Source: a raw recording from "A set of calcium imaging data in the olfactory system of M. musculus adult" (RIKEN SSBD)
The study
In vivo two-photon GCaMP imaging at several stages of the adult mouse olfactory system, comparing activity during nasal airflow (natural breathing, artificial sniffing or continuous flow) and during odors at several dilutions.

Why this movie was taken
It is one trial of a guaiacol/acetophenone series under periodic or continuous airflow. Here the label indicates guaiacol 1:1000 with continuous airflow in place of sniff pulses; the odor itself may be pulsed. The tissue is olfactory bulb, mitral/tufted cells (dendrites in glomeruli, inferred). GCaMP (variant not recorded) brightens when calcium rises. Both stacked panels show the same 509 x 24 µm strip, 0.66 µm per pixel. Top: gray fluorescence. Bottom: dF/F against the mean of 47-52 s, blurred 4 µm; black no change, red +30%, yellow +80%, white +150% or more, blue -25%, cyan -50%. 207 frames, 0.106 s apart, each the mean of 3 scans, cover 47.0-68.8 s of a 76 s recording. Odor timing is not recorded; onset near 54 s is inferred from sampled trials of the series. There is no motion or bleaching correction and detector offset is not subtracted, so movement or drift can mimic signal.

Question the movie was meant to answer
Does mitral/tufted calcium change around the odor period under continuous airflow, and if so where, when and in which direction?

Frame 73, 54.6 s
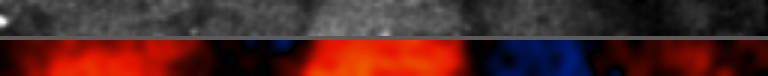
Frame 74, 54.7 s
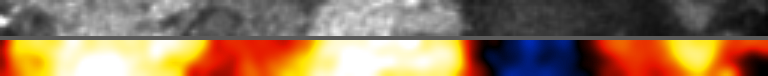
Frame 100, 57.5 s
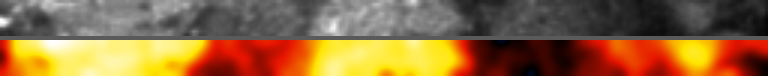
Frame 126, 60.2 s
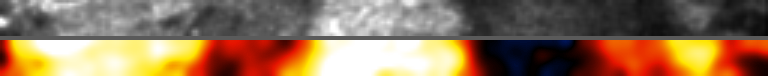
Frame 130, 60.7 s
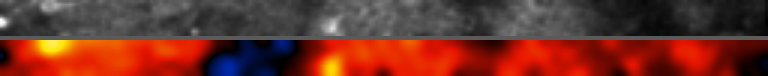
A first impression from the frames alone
One glomerular patch pulses opposite to its neighbors, and its balance moves from suppression to excess calcium over the train. Seen: the fourth patch is about 7% low at 54.6 s, when the first and third start to rise. It is deepest in the first pulses (about 17% low, 55.0 s). Later its dips shrink to 3-8% and its between-pulse rises grow to 13-24%. After the final neighbor peak it reaches about 28% (60.8 s), then holds about 13% while its neighbors undershoot. Established: periglomerular and short-axon cells can suppress mitral/tufted dendrites of neighboring glomeruli. Inference: a constant delayed input would not by itself explain the gradual sign change. Fading lateral inhibition combined with strengthening rebound or delayed excitation would. Scattered light from the third patch would be in phase, so the true dips may be larger than measured.

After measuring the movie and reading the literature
Suppressed glomerulus swings opposite to neighbors, drifting upward
In a living mouse's smell center, one patch dims each time an odor pulse brightens the patches around it, and over six seconds its average level climbs from below to above its resting brightness without its swings clearly shrinking.

The strip shows several patches of mitral/tufted dendrites, probably glomeruli. Most brighten with each odor pulse, about every 0.6 s. Patch 4 does the reverse. In movie 117 it falls as its neighbors first rise, reaching -23% against a baseline SD of 4.4%. Later troughs are about -5 to -11%, later rises +14 to +28%, and it stays about 10% high after the odor while three neighbors sit 11-16% below rest.

The effect appears in 6 of 6 trials, with two odors and two airflow modes. They appear to share one field, so this is one patch, probably in one animal. The first dip is 3.1-5.1 baseline SD in four continuous trials but only 2.4-2.6 SD in the two periodic ones, where the baseline itself oscillates. Motion and scatter do not explain it: a 3-pixel shift changes the patch by at most 2.1% in continuous trials, and light beside the patch increases during pulses. Three-scan averaging can soften dips but not invert them.

The first reader's explanation is only partly supported. Fading inhibition should shrink the swing. The midpoint rises in 6 of 6, while raw amplitude is flat or rising in 5 of 6 and ambiguous in 118. Against my reading, amplitude relative to local brightness falls slightly in 117 and 118, and in five trials once full neighbor light is removed; a calcium-sensor floor could also hide fading.

Is a separate slow positive signal needed? During the odor, not clearly: fixed weights on three neighbors, one of which adapts, predict held-out trials about as well, and better in 118. After the odor, yes in this linear test: fixed weights predict 0.04-0.07 in all six, against 0.12-0.28 observed. A slow term driven by patch 3 predicts continuous trials better, but overshoots 118 and fails in both periodic trials unless other neighbors are included. I therefore favor suppression plus a slow positive component at about 50%, with an adapting inhibitory source as the main rival.

The cause is untested. Lateral GABA is possible, but suppressed mitral/tufted calcium is nearly always paired with suppressed glutamate in PMC8059884, and suppression needs glutamate receptors in PMC8578712. Loss of excitatory drive is a serious alternative. In pulsed clean air this patch already leads its neighbors by about a quarter cycle.

The record has no paper; the likely source, Iwata et al. 2017, could not be read and may plot these trials. PMC8059884 is nearest. What remains is one glomerulus dipping with each pulse while its mean crosses from below to above rest: a new case of a known kind.

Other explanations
1. Adapting inhibitory source: inhibition of fixed strength tracks a drive that adapts like patch 2. For: matches odor-period held-out fits. Against: underpredicts post-odor elevation in 6/6, unless relief is nonlinear. About 20% alone; may coexist.
2. First reader's fading lateral inhibition plus rebound. For: shallower troughs; amplitude relative to brightness falls slightly in 117 and 118, and in 5/6 with full scatter subtraction; a GCaMP floor could compress early dips and hide fading. Against: raw amplitude flat or rising in 5/6; adding gain change to the slow model improves held-out odor-period R2 by 0.02 at most. Fading part about 15%; rebound as the slow component stays open.
3. Late-phase excitation without suppression. For: in 2/2 periodic trials patch 4 leads its neighbors by about a quarter cycle in plain air. Against: the first odor response is a drop in 6/6. About 10%.
4. Motion, focus, scatter, bleaching or detector artefact. Against: shift control, scatter sign, patch-shaped dips, six repeats, and trial 113 giving the same trace although its patch texture changed. Below 5%.

Cross-cutting: is the suppression direct GABA on mitral/tufted cells, or lost excitatory drive? PMC8059884 favors lost drive (suppressed calcium nearly always with suppressed glutamate). PMC8578712: suppression survives GABA-B block, is lost with APV+NBQX. Untested here.

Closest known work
Nearest: PMC8059884 (opened). Same: mouse M/T glomeruli; successive inhalations give adapting, facilitating, suppressive and some biphasic signals; suppressed calcium nearly always with suppressed glutamate. Left as new: one glomerulus dipping with each neighbor pulse while its mean crosses from below to above rest, without clear swing loss, and staying up after odor; not in the passages read.
PMC8578712 (opened): suppressed M/T glomeruli survive CGP35348, lost with APV+NBQX. No such sign change in passages read.
PMC6597857 (opened): inhalation-linked phasic suppression in 9% of mitral and 2% of superficial tufted cell-odor pairs, also in clean air; cell level, inhalation-triggered averages.
PMC12236928 (opened): later-glomerulus M/T cells suppressed by earlier-activated ones for over 180 ms; optogenetic probes, no train drift.
PMC6397952 (opened): M/T cells for concentration increments or decrements; spikes, different timescale.
PMC3610170 (opened): no matching passage returned.
PMC3727441 (not available): title, as cited in PMC6597857, gives biphasic inhibition-excitation in external tufted cells by short axon cells; a lead only.
PMC6367436 (not opened, abstract only): scarce lateral inhibition from few glomeruli.

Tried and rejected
Rejected: scatter (wrong sign), image shift (too small), separate dip and rise territories (overlap 85-100% in five trials). Single negative copy of patch 3 alone (underpredicts post-odor). Withdrawn: my claim that a slow term is clearly better than any alternative; three fixed neighbor weights do about as well during the odor. Not usable: soma brightness as reference; texture test in 113 (baseline correlation near 0); registration in 113, 115 and 116 (implausible jumps). Trial 118's early map missed the dip because of its earlier onset. Slope p values in a check come from overlapping windows, so are nominal. Slow time constant was fixed at 2 s in the held-out tests.

Could display or averaging create it? Each frame averages 3 scans (0.106 s; about 5.7 frames per pulse): this can soften dips and blur lag but not invert them. Times are within one frame. Measurements used the gray panel as well as the blurred color panel, and the signs agree. Display black level enlarges gray fractions; the strip is an excerpt in space (24 um) and time, so inhibitory sources outside it are unseen. Raw files were not available.

